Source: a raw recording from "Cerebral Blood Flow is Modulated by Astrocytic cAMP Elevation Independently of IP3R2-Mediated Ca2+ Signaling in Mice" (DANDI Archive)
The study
Astrocytes wrap the brain's blood vessels. The authors ask whether a rise in astrocyte cAMP changes vessel diameter, and whether that needs calcium release through the IP3 receptor type 2 (IP3R2). bPAC, a bacterial enzyme that makes cAMP under blue light, was expressed in mouse cortical astrocytes by AAV.

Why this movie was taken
It is one of many recordings in the collection, which also includes wild-type, startle and whisker-stimulation comparisons; it was not chosen for what it shows. An awake female IP3R2 knockout mouse, 14 weeks, with bPAC in astrocytes, received 1 s of blue light. Somatosensory cortex is viewed from above with a one-photon macroscope. Left: fluorescence of a red astrocyte calcium indicator, brighter as calcium rises; vessels are dark, single cells are not resolved. Right: smoothed change from the first 14 s, -20% (black) to +20% (white), mid-grey for none. Blue light is on from 14.2 to 15.2 s; the even flash then is light leaking into the camera. The excerpt runs 0 to 89.4 s, 150 frames about 0.6 s apart, each averaging 3 raw frames. Motion and bleaching are uncorrected; these and blood volume also change brightness. Scale not recorded.

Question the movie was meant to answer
In a mouse lacking IP3R2, does the astrocyte calcium signal or the appearance of the vessels change after the blue-light pulse, and if so when, where and in which direction?

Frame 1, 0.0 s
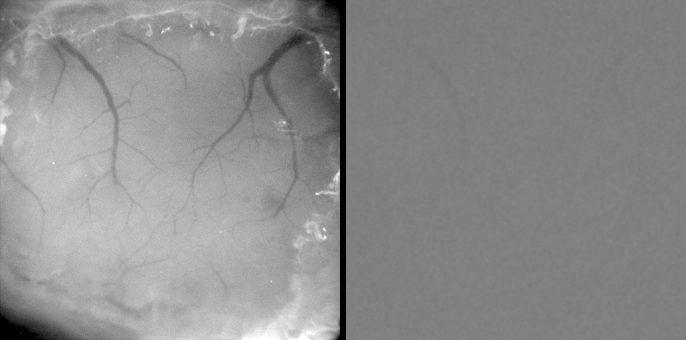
Astrocytes tile this patch of somatosensory cortex, and their endfeet ensheathe the vessels that feed and drain it. The indicator in them glows as a diffuse haze, with their overlapping processes blurred together. Blood absorbs light, so surface vessels stand out as dark trees, with a few thick trunks dividing into fine branches. Whether each trunk is an artery or a vein cannot be settled from this view.

In wild-type astrocytes, Gq-coupled receptors make IP3, which opens IP3R2 on the endoplasmic reticulum and releases calcium. This knockout lacks that main store-release route, though calcium entry across the plasma membrane and other IP3 receptors could remain. Blue light will make bPAC produce cAMP directly, bypassing receptors. cAMP could act on vessels through PKA, metabolism or released messengers, so the test is whether calcium or vessels respond without IP3R2.

For now the astrocytes are at rest, with no light delivered: the change map is almost uniformly at zero, so calcium lies close to its baseline average. Faint darker traces along the large trunks suggest slightly more blood or a wider lumen than that average, as spontaneous vasomotion in an awake mouse might produce, but a tiny brain shift would look similar.

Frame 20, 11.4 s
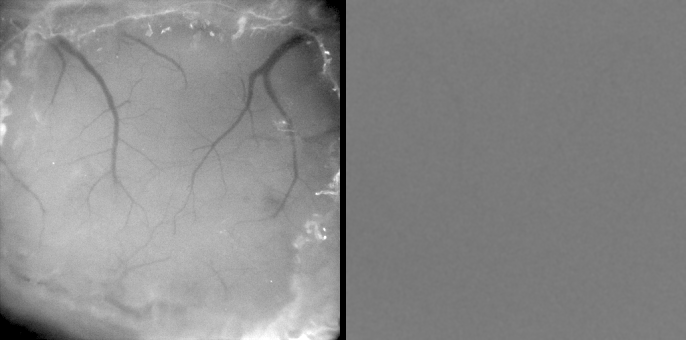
The astrocytes remain at rest and no blue light has arrived, so this stretch defines the system's spontaneous variation. Their calcium signal stays within about a percent of its average, slightly up in the first few seconds and again near 10 s, down near 6 s and slightly down now. These changes spread almost evenly across the cortex, with no local hotspot or travelling wave. That evenness suggests a shared influence, such as blood volume or lamp output, more than calcium release in particular astrocytes, although a weak synchronous calcium change cannot be excluded.

The large trunks alternate faintly: slightly darker than average at first, lighter near 3.6 s, darker near 6 s, lighter again near 10 s and slightly darker now. The tissue keeps still, so these are small changes in blood content or calibre, probably vasomotion, with roughly six seconds between the lighter phases. The surrounding cortex is brightest at the lighter phases and dimmest at two of the darker ones, so blood probably shades the calcium signal too. A response to cAMP will have to exceed these fluctuations or outlast them.

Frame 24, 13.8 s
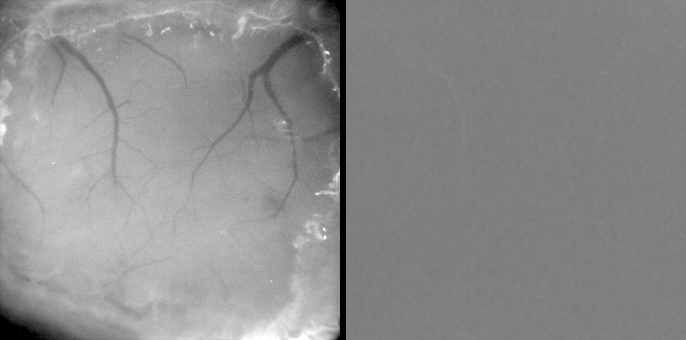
The astrocytes reach the end of the baseline still at rest. The indicator recovers from its slight dip and ends at its average, rising evenly over the cortex with no hotspot or wave, so nothing here points to calcium release in particular astrocytes. bPAC has not yet been lit, so this drift cannot come from the light-driven cAMP.

The large trunks, nearly invisible in the change map through 13.2 s, turn faintly lighter at 13.8 s, most clearly along the long trunk nearer the left edge and more weakly along the forked one. Less blood in the light path, from slight narrowing or a fall in blood content, would do this. It is fainter than the lightening near 10 s, so it is probably another spontaneous fluctuation. The timing matters, though: because this lightening began before the pulse, a similar faint trace just afterward would not by itself show a vessel response to cAMP.

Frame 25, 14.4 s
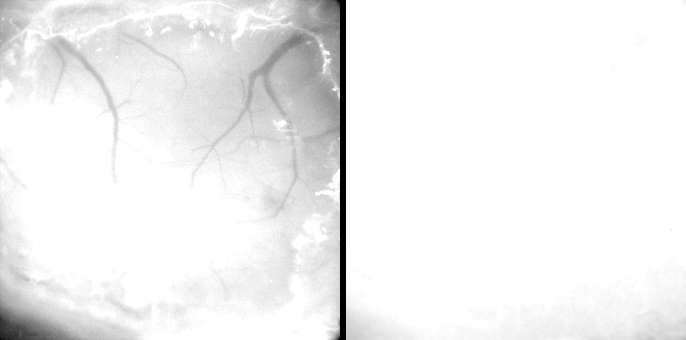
The blue light has now reached the astrocytes, so this is when bPAC should start turning ATP into cAMP. From other work, bPAC switches on within a second or so and stays active for several to tens of seconds in the dark. cAMP could therefore keep building after the pulse, and any effect through PKA would follow later still. No cAMP is measured here, so its rise is inferred.

The astrocytes' calcium cannot be read in this frame. The change map goes past +20% almost everywhere within one frame, slightly less along the lower margin, which is the light leak and not a calcium surge. The large trunks keep their course and show no obvious change in width. Branches lost over the brightest cortex are washed out by the leak, not constricted. Whether the faint lightening of the trunks before the pulse continues is hidden too, so the response has to be judged after 15.2 s.

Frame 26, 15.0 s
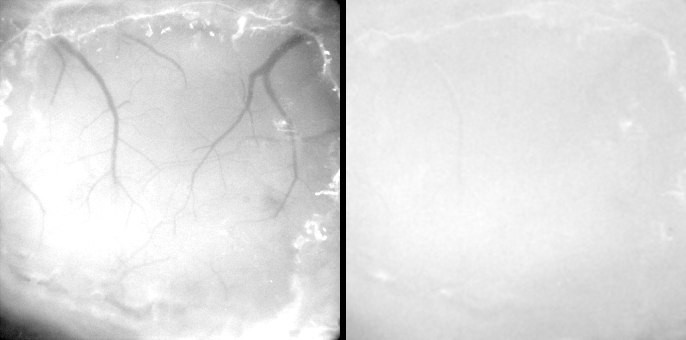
The astrocytes are at the end of the light pulse, so bPAC has probably been making cAMP for most of a second, but no separable calcium response shows yet. The change map falls from beyond +20% to roughly +13 to +19% within one frame, and the fall is broad across the cortex. That is too abrupt and widespread for calcium clearance, which in astrocytes usually takes seconds. This averaged frame probably mixes lit and unlit moments, so the remaining brightness is still at least partly leak.

The fine branches washed out at 14.4 s are back along continuous courses, which supports the earlier reading that they were hidden, not constricted. Both trunks now carry a faint darker trace, because they gained less brightness than the tissue beside them. A sudden dilation could do this, but so would leak light that comes mainly from the tissue and is absorbed by blood, so it is not evidence of a vessel response to cAMP.

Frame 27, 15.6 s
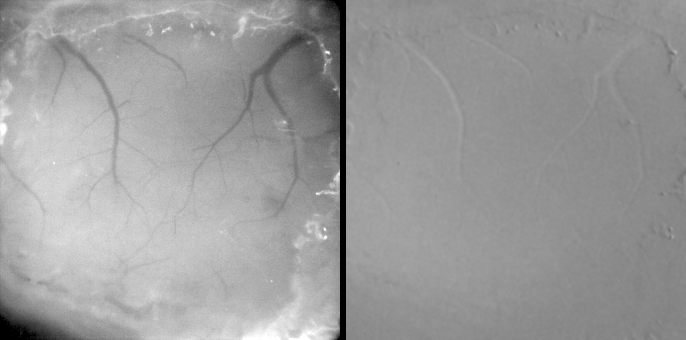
With the light off, a patch of astrocytes stands out: their calcium signal is about 5% above baseline in the cortex between the lower end of the long trunk and the nearer window margin. Away from it the excess falls away gradually, to about 2% around the forked trunk on the far side. The leak at 15.0 s was nearly even, so leftover light would not leave such a patch. A calcium rise needing no IP3R2, through membrane entry or another store route, fits if these astrocytes express more bPAC or received more blue light. Some red indicators also brighten directly after blue light, however, and that could follow expression or illumination too, so one frame cannot decide it.

The surface vessels now stand out as lighter traces, along the long trunk, both arms of the forked trunk and the short vessel between them. Less blood in the light path would do this, but the lightening is no larger than the swings before the pulse and no trunk is thinner. Paired light and dark edges around the window margin show that the whole field has shifted slightly, perhaps because the mouse moved at the flash. A cAMP-driven constriction is therefore possible but unproven; it would have to persist or grow.

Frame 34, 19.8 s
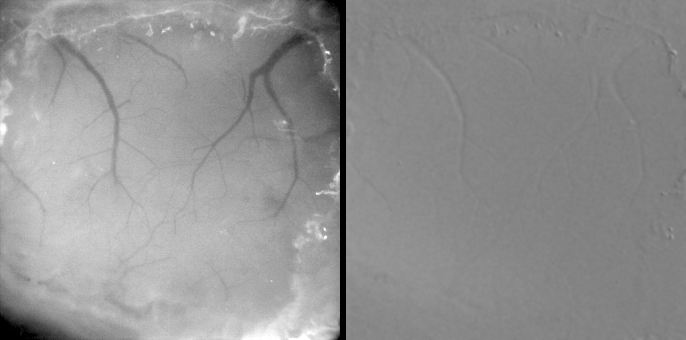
The astrocytes in the responding patch hold their calcium signal about 5% above baseline for some four seconds, then let it fall. It dips to about 4% at 18.0 s, returns to 5% at 18.6–19.2 s and drops to just under 3% at 19.8 s, while the cortex around the forked trunk stays near 1% and reaches almost zero. The patch does not travel. A brief calcium rise independent of IP3R2 is now the better reading: photoactivation of the red indicator R-GECO1 fades within about a second [PMC3586699] and should not rebound. The dip and rebound are shared across the field, though, so blood volume or lamp output shapes part of the course. bPAC's activity decays in the dark with a time constant of about 10 s [PMC8522238], so cAMP is probably still elevated as the signal falls.

The surface vessels do not build on their earlier lightening. The long trunk and its lower branches now carry a light edge beside a dark one, and the forked trunk's trace is weaker. Paired edges come from the sideways shift; allowing for it, both trunks are back at their resting darkness by 19.8 s, and neither is thinner. The possible constriction at 15.6 s therefore loses support.

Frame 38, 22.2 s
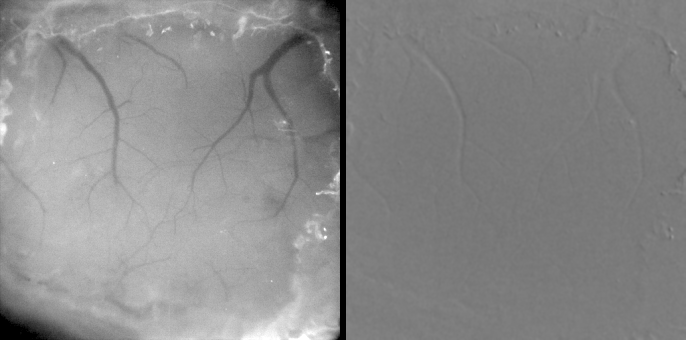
The astrocytes' calcium rise ends during this interval. In the responding patch the signal goes from just under 3% to about 1% above baseline by 20.4 s and slips just below it by 22.2 s, seven seconds after the light ended; elsewhere it drifts from near zero to about -1%. The patch fades in place, without a wave, until it no longer stands out. The tissue stays shifted throughout while the patch disappears, so displacement did not create it. Calcium clearance would explain the fade; an indicator relaxing slowly after blue light remains possible. The knockout shows no sustained calcium rise even though cAMP is probably still high. The slight general fall matches the resting drift.

The surface vessels hold their faint light traces, still paired with a dark edge along the long trunk. The forked trunk's finer branches show slightly more clearly, but no vessel visibly narrows or widens. Obvious darkening of the trunks, as clear dilation would give, is absent; a small constriction remains possible but unproven.

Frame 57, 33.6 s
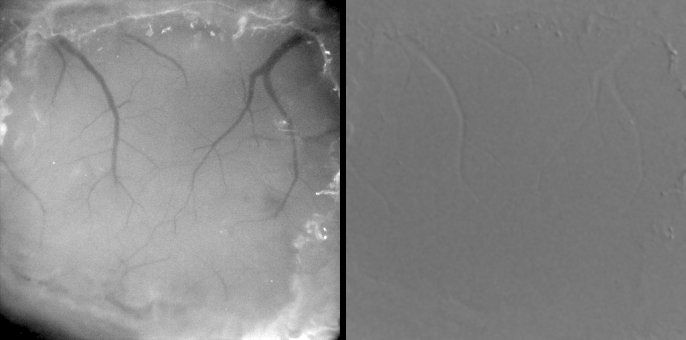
The surface vessels lighten more than at any time so far. Both trunks begin to pale near 23.4 s, reach their palest between 26.4 and 28.8 s, about 11 to 14 s after the light, and are close to their resting darkness by 30.0 s. The long trunk loses roughly a tenth of its contrast and the forked trunk about 6%. The shift of the tissue stays constant meanwhile, so movement does not explain it; less blood in the trunks, or narrowing too small to see, would. Neither trunk is measurably thinner. The lightening barely exceeds the swings before the pulse and reverses within about a second, so a large spontaneous fluctuation is as likely as a delayed effect of cAMP.

The astrocytes' signal sinks from about -1% to roughly -2% by 33.6 s, with brief recoveries near 24 and 28.2 s. The deficit covers the whole cortex and runs up to a percent deeper where the early rise occurred. Lower calcium there is possible, as is bleaching by the pulse. No delayed calcium rise has appeared in this knockout.

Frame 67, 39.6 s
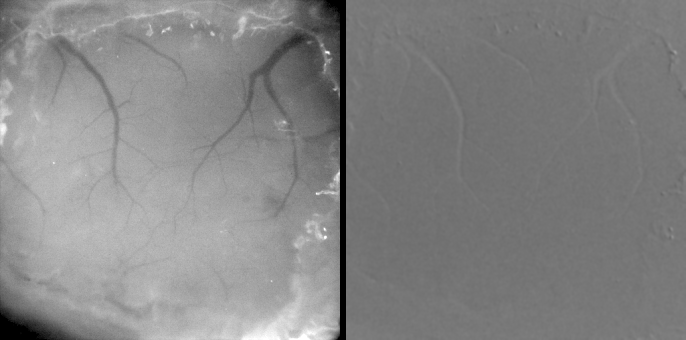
The astrocytes' signal levels off, staying about 2% below its resting average from 33.6 to 39.6 s, with changes between frames no larger than flicker. About 24 s after the light, the knockout cortex still shows no delayed calcium rise, hotspot or wave. Steady bleaching alone should keep lowering the signal, so this plateau suggests something else contributes or offsets it, perhaps blood volume; a small, lasting fall in calcium also remains possible.

The surface vessels fluctuate more than the astrocytes. The forked trunk's light trace is patchy through most of the interval, then at 39.6 s becomes clearer along its stem, both arms and the finer branches, while the long trunk also looks slightly lighter. Less blood in these vessels or slight narrowing would do this, and it argues against obvious dilation. It rests on a single frame, though, the tissue remains shifted, and no trunk is measurably thinner, so it needs to persist before it counts as a response.

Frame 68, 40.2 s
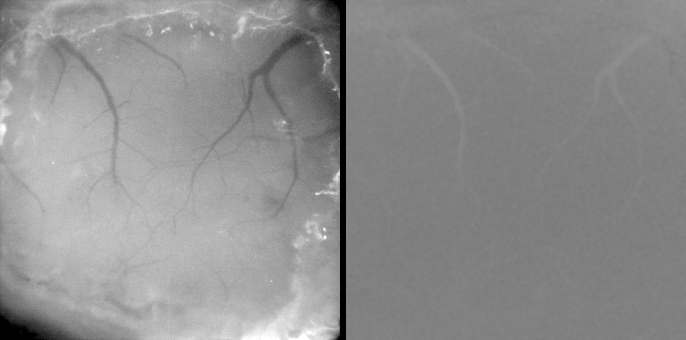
The brain appears to slip back close to its resting position within one frame, probably because the mouse moved. The dark edge beside the long trunk disappears, as do the paired edges around the window margin. In the same 0.6 s the astrocytes' signal steps from about 2% below baseline to around zero or slightly above, across the whole cortex and without a hotspot or wave. A rise this abrupt, coinciding with the shift, points to position, focus or a global light change rather than a delayed calcium rise. The earlier deficit and its plateau may therefore have been partly optical, not mainly blood volume or lower calcium.

The vessels are now easier to judge. The long trunk keeps a light band across its width, and the forked trunk's stem and arms stay lighter, so sideways shift no longer readily explains these traces. Less blood or slight narrowing gains support, though a focus change could mimic it and no trunk is measurably thinner; it must persist.

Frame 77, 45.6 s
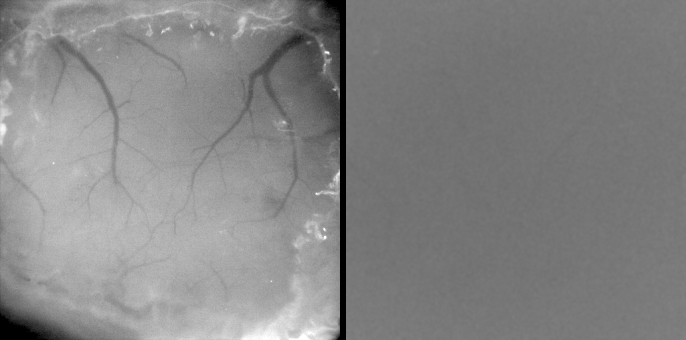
The surface vessels return to about their baseline appearance, so the knockout shows no sustained constriction 30 s after the light. The light traces peak at 40.2–40.8 s, when the trunks lose about 11–14% of their contrast and even fine branches show, fade by 42 s, return near 43.8 s and are nearly gone at 45.6 s. The tissue overshoots to the other side of its resting position at 40.8 s and is back by 42 s, so movement accompanies the first peak. The second comes with the tissue still and so points to less blood in the trunks. No trunk visibly changes width, and the trunks pale much more than the window margin does, so defocus alone is a poor explanation.

The astrocytes' signal rises slightly further at 40.8 s, then falls to about 2% below baseline, with no hotspot or wave. The upward step was therefore transient, and its timing with the vessel traces favours a shared optical or blood-volume cause over calcium release. The deficit has returned although the tissue is back in place, so displacement was not its cause. A small, lasting calcium decrease remains possible, though bleaching would look similar.

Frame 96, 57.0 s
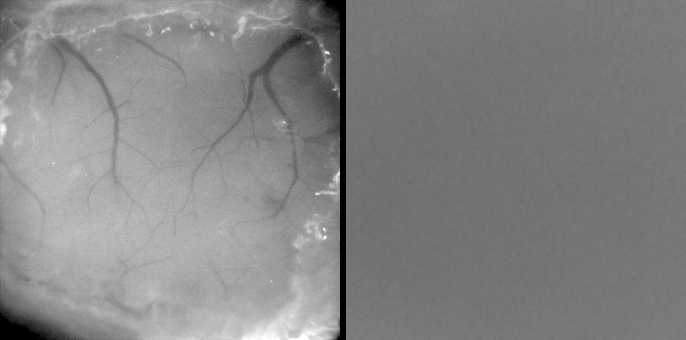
The astrocytes stay at rest through this interval, with their signal hovering about 1 to 2% below baseline and ending close to where it was at 45.6 s. About 42 s after the pulse, bPAC has probably largely relaxed in the dark and phosphodiesterases should be clearing cAMP, so a delayed calcium rise is becoming less likely; no hotspot or wave appears. The small deficit has stopped deepening, which still leaves bleaching, blood volume or slightly lower calcium unresolved.

The large vessels lighten faintly and briefly, along the long trunk and the fork near 49.2 s and more weakly near 53.4 s, with almost no trace between or afterward. The cortex brightens by roughly a percent at the same moments, so a passing fall in blood content or a slight focus change could drive both. These reversals resemble the swings before the pulse, so they are probably vasomotion or small movements, not a lasting cAMP response. No trunk visibly changes width.

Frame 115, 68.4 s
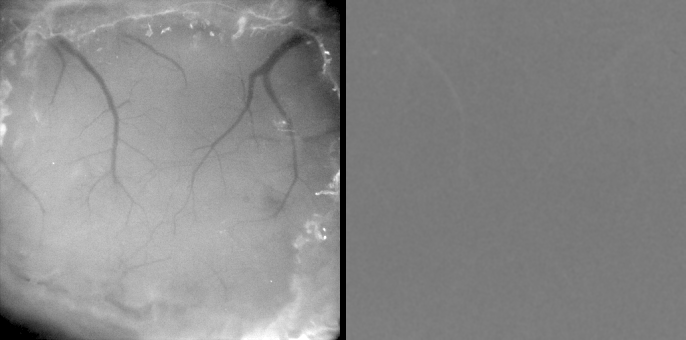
The surface vessels go through another brief, reversible change, which fits a blood-volume swing better than a delayed cAMP response. The lightening begins at 59.4 s; by 60.0–60.6 s both trunks, the forked trunk's arms and the short vessel between the trunks have lost roughly a tenth of their contrast, and by 61.8 s the traces are gone. They return weakly near 63 s and again at 68.4 s, mainly along the long trunk. The tissue shifts very slightly at 58.8 s, before the lightening, and does not shift back when the lightening ends. Less blood in the trunks therefore explains the traces better than movement, though a small movement or arousal may have set the swing off. No trunk visibly narrows.

The astrocytes' signal stays about 1 to 2% below baseline, except that it rises to about -0.5% at 60.6 s and drops past -2% at 61.8 s, evenly and without a hotspot or wave; it is higher again at 68.4 s. Because the deficit partly reverses, bleaching alone cannot explain it; shifting blood volume probably contributes. Some 53 s after the pulse, this knockout still shows no clear calcium rise.

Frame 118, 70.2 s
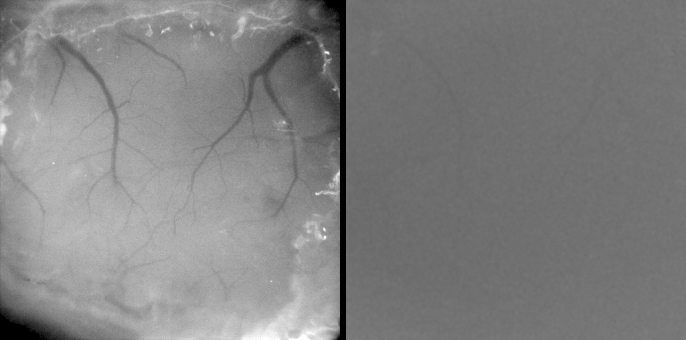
The surface vessels swing from slightly lighter to slightly darker than baseline in under two seconds, probably because more blood has entered them. The long trunk's light trace is still present at 69.0 s, gone by 69.6 s and replaced by a thin dark one at 70.2 s, when the forked trunk's stem and arms darken too. This is the first darkening shared by both trunks since the pulse, and without a paired light edge it is not a simple sideways shift. Slight dilation would fit, but no trunk is visibly wider, and sharper focus would also deepen dark vessels.

The astrocytes' signal falls with it, from about 1% to 2–3% below baseline, evenly and without a hotspot or wave. Extra blood absorbing the fluorescence could explain both changes, though a small calcium fall remains possible. Similar faint trunk darkening occurred before the light, so 55 s after the pulse this is more likely spontaneous or linked to movement or arousal than driven by cAMP, unless it persists.

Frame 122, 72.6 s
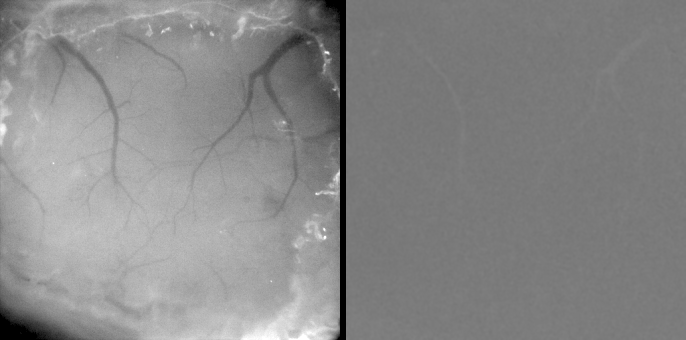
The surface vessels reverse again, so the shared darkening at 70.2 s was not the start of a lasting dilation. The dark traces are nearly gone by 70.8 s, the upper long trunk turns faintly lighter at 71.4 s, and by 72.0 s both trunks are lighter than baseline, as they still are at 72.6 s, with the forked trunk's stem and arms included. Less blood in the light path would do this, but no trunk visibly narrows. The swing from light to dark and back took about three seconds, quicker than the vasomotion near 0.1 Hz described in other work [PMC11023696]. The tissue holds still throughout, so movement does not explain it; a passing pulse of blood volume probably does.

The astrocytes' signal recovers with the vessels, from 2–3% to about 1% below baseline, evenly and without a hotspot or wave. The window margin brightens too, by somewhat less, so part of this recovery is a field-wide light change and not calcium. This shared reversal favours a blood-volume or optical cause over a calcium fall and recovery. Some 57 s after the light, neither change looks like a sustained response to cAMP.

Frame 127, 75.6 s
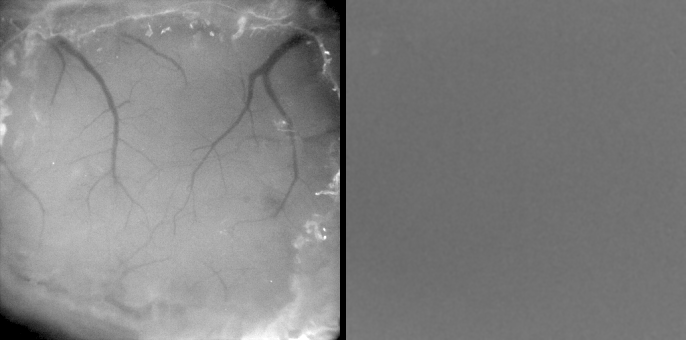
The surface vessels lose their lightening within about a second, so this was another passing fluctuation and not a constriction. The traces are faint at 73.2 s, on the forked trunk's stem and barely on the long trunk, and essentially gone from 73.8 s. No trunk visibly changes width, and no dark trace follows as it did at 70.2 s.

The astrocytes' signal falls over the same second, from about 1% to 2–3% below baseline, recovers slightly, then ends near 3% below at 75.6 s, evenly and without a hotspot or wave. The trunks now dim in proportion with the tissue around them, which suggests a global influence such as lamp output, bleaching or a little more blood in the capillary bed. A small, synchronous calcium fall cannot be excluded, but 60 s after the light its stop-start course is hard to tie to cAMP, which is probably declining. This knockout still shows no delayed calcium rise.

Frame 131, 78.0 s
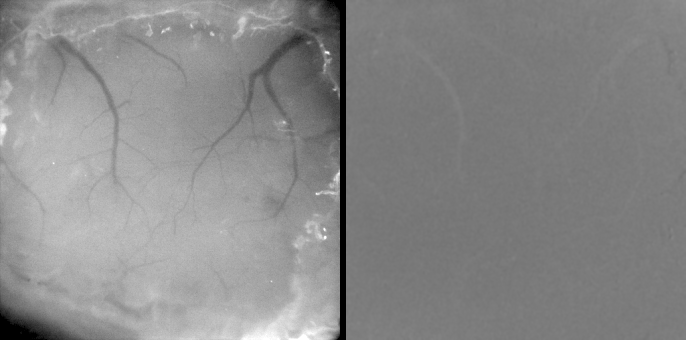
The surface vessels enter another faint lightening, probably as a little blood leaves the light path, in the same reversible pattern seen before. It builds over about two seconds: a short stretch of the long trunk is just detectable at 76.8 s, most of its length by 77.4 s, and at 78.0 s the forked trunk's stem and arms have joined weakly. The gradual build fits a blood-content swing better than a sudden jolt. Even so, small marks at the window margin at 78.0 s suggest slight movement or defocus contributes, and no trunk visibly narrows.

The astrocytes' signal rises alongside, from about 3% to 1% below baseline, evenly and without a hotspot or wave. This recovery shows that the dip at 75.6 s was not mainly bleaching. Less blood absorbing the fluorescence could lift tissue and vessels together, though a small synchronous calcium change cannot be excluded. Some 63 s after the light, repeated reversals still argue against a sustained cAMP response.

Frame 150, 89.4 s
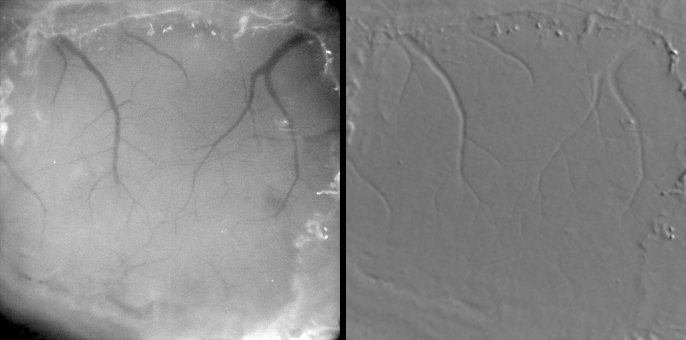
The mouse probably moves and settles into a new posture soon after 78.0 s. The whole field begins to slide at 78.6 s, is displaced furthest at 79.8 s, slips partly back by 81.0 s and stays displaced to the end. The trunks, fine branches and bright window margin all carry paired light and dark edges, as a largely rigid shift would produce.

The surface vessels also lighten beyond what the shift explains. The lightening seen at 78.0 s carries on, and by 81.0–81.6 s the long trunk has lost about a fifth of its contrast and the forked trunk about 15%, the largest change of the movie, while the window margin loses about 5%. Most of it reverses by 83.4 s, leaving the long trunk roughly a tenth lighter and the forked trunk about 5%. Less blood in the trunks would do this, perhaps with the movement, though a change in focus or tilt may add to it. No trunk visibly changes width.

Between the vessels, the astrocytes' signal touches baseline at 78.6 s, then stays about 1 to 2% below it, with no hotspot, wave or late surge as cAMP probably declines. Over the 74 s after the light, this knockout shows one brief, local signal rise, probably calcium, and vessel changes that come and go. Because cAMP was not measured, this single trial cannot show that cAMP acts on vessels only through IP3R2.

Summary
Astrocytes ensheathe cortical vessels. Here blue light should make bPAC produce cAMP in them, without the IP3R2 route for releasing stored calcium. From 0 to 13.8 s, the calcium signal varied evenly by about a percent and the trunks alternately lightened and darkened faintly. The brightening at 14.4–15.0 s was mostly light leak. At 15.6 s a local patch remained about 5% bright, between the lower end of the long trunk and the nearer window margin, against 1–2% on the far side. It held until 19.2 s, with a small dip, and was gone by 22.2 s; the signal then sank to about 2% below baseline. The tissue was shifted slightly from 15.6 to 39.6 s. The trunks paled at 26.4–28.8 s and again at 40.2–40.8 s, when the tissue moved back, and looked near baseline at 45.6 s. Later trunk changes were brief and reversible: lighter near 60 s, darker at 70.2 s, lighter at 72.6 and 78.0 s. A larger shift from 78.6 s brought the strongest lightening, at 81.0–81.6 s. No travelling wave or late surge appeared. The cAMP rise is inferred, not measured.

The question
The movie answers this partly. After the pulse the indicator brightened in one patch, by about 5%, from the first readable frame to 19.2 s, and returned to baseline by 22.2 s. That is probably a small calcium rise without IP3R2. A field-wide deficit of roughly 1–2% followed; since the window margin shared much of the fluctuation, it need not be calcium. In three other knockout recordings the same side brightened by about 4–7% at its peak; one wild-type recording reached about 14%. That comparison suits a response reduced without IP3R2, but sex, age and probably expression differ.

The vessels showed no lasting response. Their changes were mostly lightenings, the direction of less blood or narrowing, but trunk width did not measurably change, and the early ones were little larger than the swings before the light. Blue light alone can dilate arterioles [PMC5290324]; no clear dilation was seen. Small or brief calibre changes cannot be excluded, and one trial cannot establish IP3R2 dependence.

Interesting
1. The patch at 15.6–19.2 s stayed near 5% and partly rebounded. Photoactivation of R-GECO1 fades within about a second [PMC3586699], and in other knockout recordings the patch peaked one to four seconds after the light, so calcium entry or another store route is more likely. Small calcium events do persist in IP3R2 knockout astrocytes [PMC12293227]. Confidence that it exists is high; that it is calcium, moderate. Blue light without bPAC, and a calcium-insensitive red fluorophore, would test it.

2. Probable movements near 40.2 and 79.8 s brought no calcium surge. In wild-type mice, arousal often raises astrocyte calcium through noradrenaline and IP3R2, so its absence could reflect the knockout. Confidence is low, because behaviour was not shown. Synchronised video or pupil tracking, with startled wild-type and knockout mice, would test it.

3. Trunks and tissue brightened and dimmed together over seconds, for example between 69.0 and 72.6 s, with the tissue still. Blood volume may be distorting the calcium reading, alongside a field-wide light change that also reached the window margin. Confidence in the coupling is moderate; in its cause, low. Motion-corrected haemoglobin reflectance imaging with a plasma dye to measure diameter would test it.

